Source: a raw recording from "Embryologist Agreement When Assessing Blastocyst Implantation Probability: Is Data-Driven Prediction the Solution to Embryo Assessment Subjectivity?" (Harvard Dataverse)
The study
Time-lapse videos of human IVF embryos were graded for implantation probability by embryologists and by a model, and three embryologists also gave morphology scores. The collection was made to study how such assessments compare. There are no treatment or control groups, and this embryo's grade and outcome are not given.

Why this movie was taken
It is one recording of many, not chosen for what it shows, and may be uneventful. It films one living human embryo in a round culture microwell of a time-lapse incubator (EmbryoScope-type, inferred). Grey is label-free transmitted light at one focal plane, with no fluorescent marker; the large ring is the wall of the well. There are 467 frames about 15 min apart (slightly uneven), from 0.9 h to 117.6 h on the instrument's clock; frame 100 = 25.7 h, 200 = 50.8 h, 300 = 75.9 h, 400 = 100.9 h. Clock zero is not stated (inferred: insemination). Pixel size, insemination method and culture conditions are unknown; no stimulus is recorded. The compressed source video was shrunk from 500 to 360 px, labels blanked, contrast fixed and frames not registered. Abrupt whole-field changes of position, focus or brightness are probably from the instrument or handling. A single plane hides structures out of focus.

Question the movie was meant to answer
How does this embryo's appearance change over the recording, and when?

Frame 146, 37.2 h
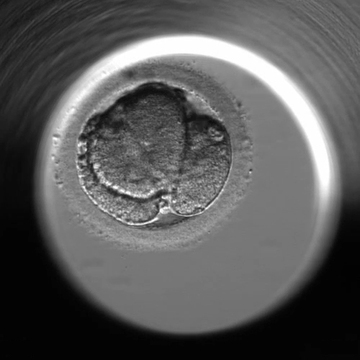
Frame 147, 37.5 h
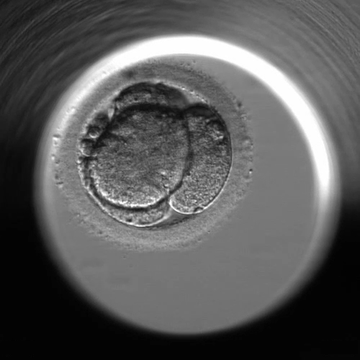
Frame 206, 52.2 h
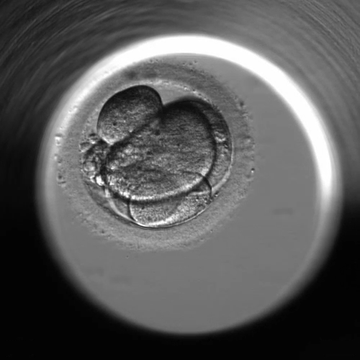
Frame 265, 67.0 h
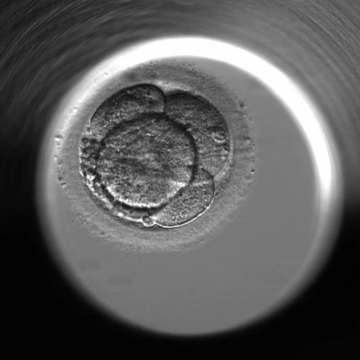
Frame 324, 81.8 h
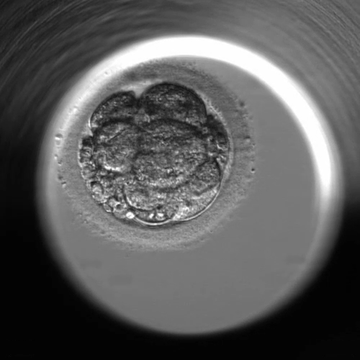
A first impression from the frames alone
A blastomere reverses its cleavage, then makes one apparently clean two-way division 21-22 h later. Seen: the front cell pinches into two lobes at 47.7-48.0 h and has one smooth outline again by 49.5 h. It keeps its width until 69.3 h, then splits by 69.5 h into two daughters, the clearer just under 0.8 of the mother's diameter. Known: reverse cleavage is common in human embryos, and failed cytokinesis can leave two nuclei and extra centrosomes, which can cause multipolar division. Inference: only two bodies separate in this plane, so the cell may have clustered its poles, merged its nuclei onto one spindle, or never segregated its chromosomes the first time. The route from reversal to the same cell's next division is rarely followable without labels.

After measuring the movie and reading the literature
A reversed cell division, then a later split
In one human embryo, one cell pinched in two, looked like a single cell again within about two hours, and about 21.5 hours later split into at least two cells; whether there were exactly two, and what happened to its DNA, could not be seen.

Two tests that the claim of a clean two-way division needs could not be run: other focal planes for a hidden daughter, and nuclear or DNA labels. The one available check, volume, came out somewhat against it. What is kept is narrower: in 1 of 1 cell followed, in 1 of 4 movies, cleavage reversed and the same cell later split into at least two.

The front blastomere is round at 47.5 h, pinches into a dumbbell, and by 48.0 h shows two nearly separate lobes. It then ruffles as one body and is smooth by about 49.5 h. Well background and mean brightness stay steady, so this is not a handling or focus jump. Overlap is unlikely: the outline is 100 px across before and 102 px after, where one daughter would be about 79 px. It stays near 97-104 px until 69.3 h, apart from frames 205-215, where tracing failed and the cell was followed by eye.

At 69.5 h that body splits into two visible bodies of about 76 and 71 px. If spherical, they hold 76-86% of a 100 px mother, or 68-78% of the 103.6 px mother measured just before. From 70.5 h another oval appears in or behind the left one. Flattening and siblings behind could explain this; so could a third daughter.

The embryo probably had not waited at four cells. Two neighbours measure about 61-68 px after 49 h, by hand-fitted ellipses whose error is near 8%, and movement bursts at 47.7-49.5 and 51.5-53 h suggest sibling divisions. What looks like a sibling divides at about 70.8 h. The simplest inference is that the front cell lost one cytokinesis but kept cycling and divided with the next wave, 21.8 h later. Doubled DNA, extra centrosomes and spindle merging are untested.

Reversal alone appears in one of three other movies, LIDI_1272 at about 43-44.5 h, and was not seen in sampled frames of two others. No second case could be followed to its next division.

Reverse cleavage is well known: about 26% of 1,453 biopsied human blastocysts, without a link to ploidy (PMC9356443), and 7% in another series (PMC4074839). In labelled mouse embryos, binucleate blastomeres usually merge two spindles into one (PMC6811537), a precedent only. I found no open paper following a reversed human blastomere to its next division, but searches covered titles and abstracts, and the source paper was unavailable. This is one example of a known behaviour; its less ordinary feature, an exactly two-way outcome, is not secure.

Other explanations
1. Overlap: the cell truly divided and one daughter hid behind the other. For: single plane, crowded rearrangement. Against: the re-formed outline is 100-102 px, not about 79 px. About 8%.
2. Refusion after complete separation rather than a regressing furrow. For: lobes nearly separate at 189. A thin bridge cannot be seen at this spacing. About 35% within reversal.
3. Three-way or two-step division at 69.5-71.5 h. For: summed volume 0.68-0.86 of the mother; L daughter small; extra oval at 279-283. Against: flattening and siblings behind could do the same; only two bodies are seen at 275-278. About 40%.
4. Furrowing without chromosome segregation, then an ordinary division. Untestable without DNA. About 15%.
5. Whole-embryo delay at four cells. Against: neighbours measure 61-68 px before 69.5 h, though flattening is uncontrolled. About 10-15%.
6. Instrument jump or splice. Against: background and mean brightness steady. Below 1%.

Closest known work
PMC9356443 (opened) is nearest: reverse cleavage in about 26% of 1,453 biopsied human blastocysts, unrelated to ploidy, with lower blastocyst quality and poorer synchrony. It cites Liu et al. at 27.4% and Hickman et al. at 6.8%. Same: refusion before 8 cells in an embryo that reaches blastocyst. Left as new: only a single-cell follow-up to the next division, with daughter number unresolved; the passages read give no such follow-up.
PMC4074839 (opened): re-absorption of a blastomere in 7% of embryos, about 40% of these forming freezable blastocysts. No single-cell follow-up in the passages read.
PMC6811537 (opened): binucleate tetraploid mouse blastomeres form two spindles that fuse into one; multipolar spindles are rare. Different: mouse, no centrioles, labelled.
PMC5355243 (abstract only): binucleate human bronchial cells divide in bipolar or multipolar fashion. Different cell type.

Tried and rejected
Raw-data handling: no projection or averaging is involved, but the movie is one compressed, shrunken plane every 15 min. That excerpting could by itself hide a third daughter or make two overlapping cells look like one; it is less able to produce a whole-cell-sized outline for 20 h.
The automatic zygote trace failed (wrong contour), so there is no zygote-based volume check. Frames 205-215 of the trace were discarded. Frames 187-284 were inspected with contrast enhancement for nuclei: none could be assigned to the front cell. A second reversal in the left daughter at 279-281 cannot be told from a cell behind. A full cell count at 53-69 h was not possible in one plane. Movement bursts only mark division waves and do not say which cell moved; positive control: they rise at the visible 2- and 4-cell divisions at 27-29 and 37-39 h.

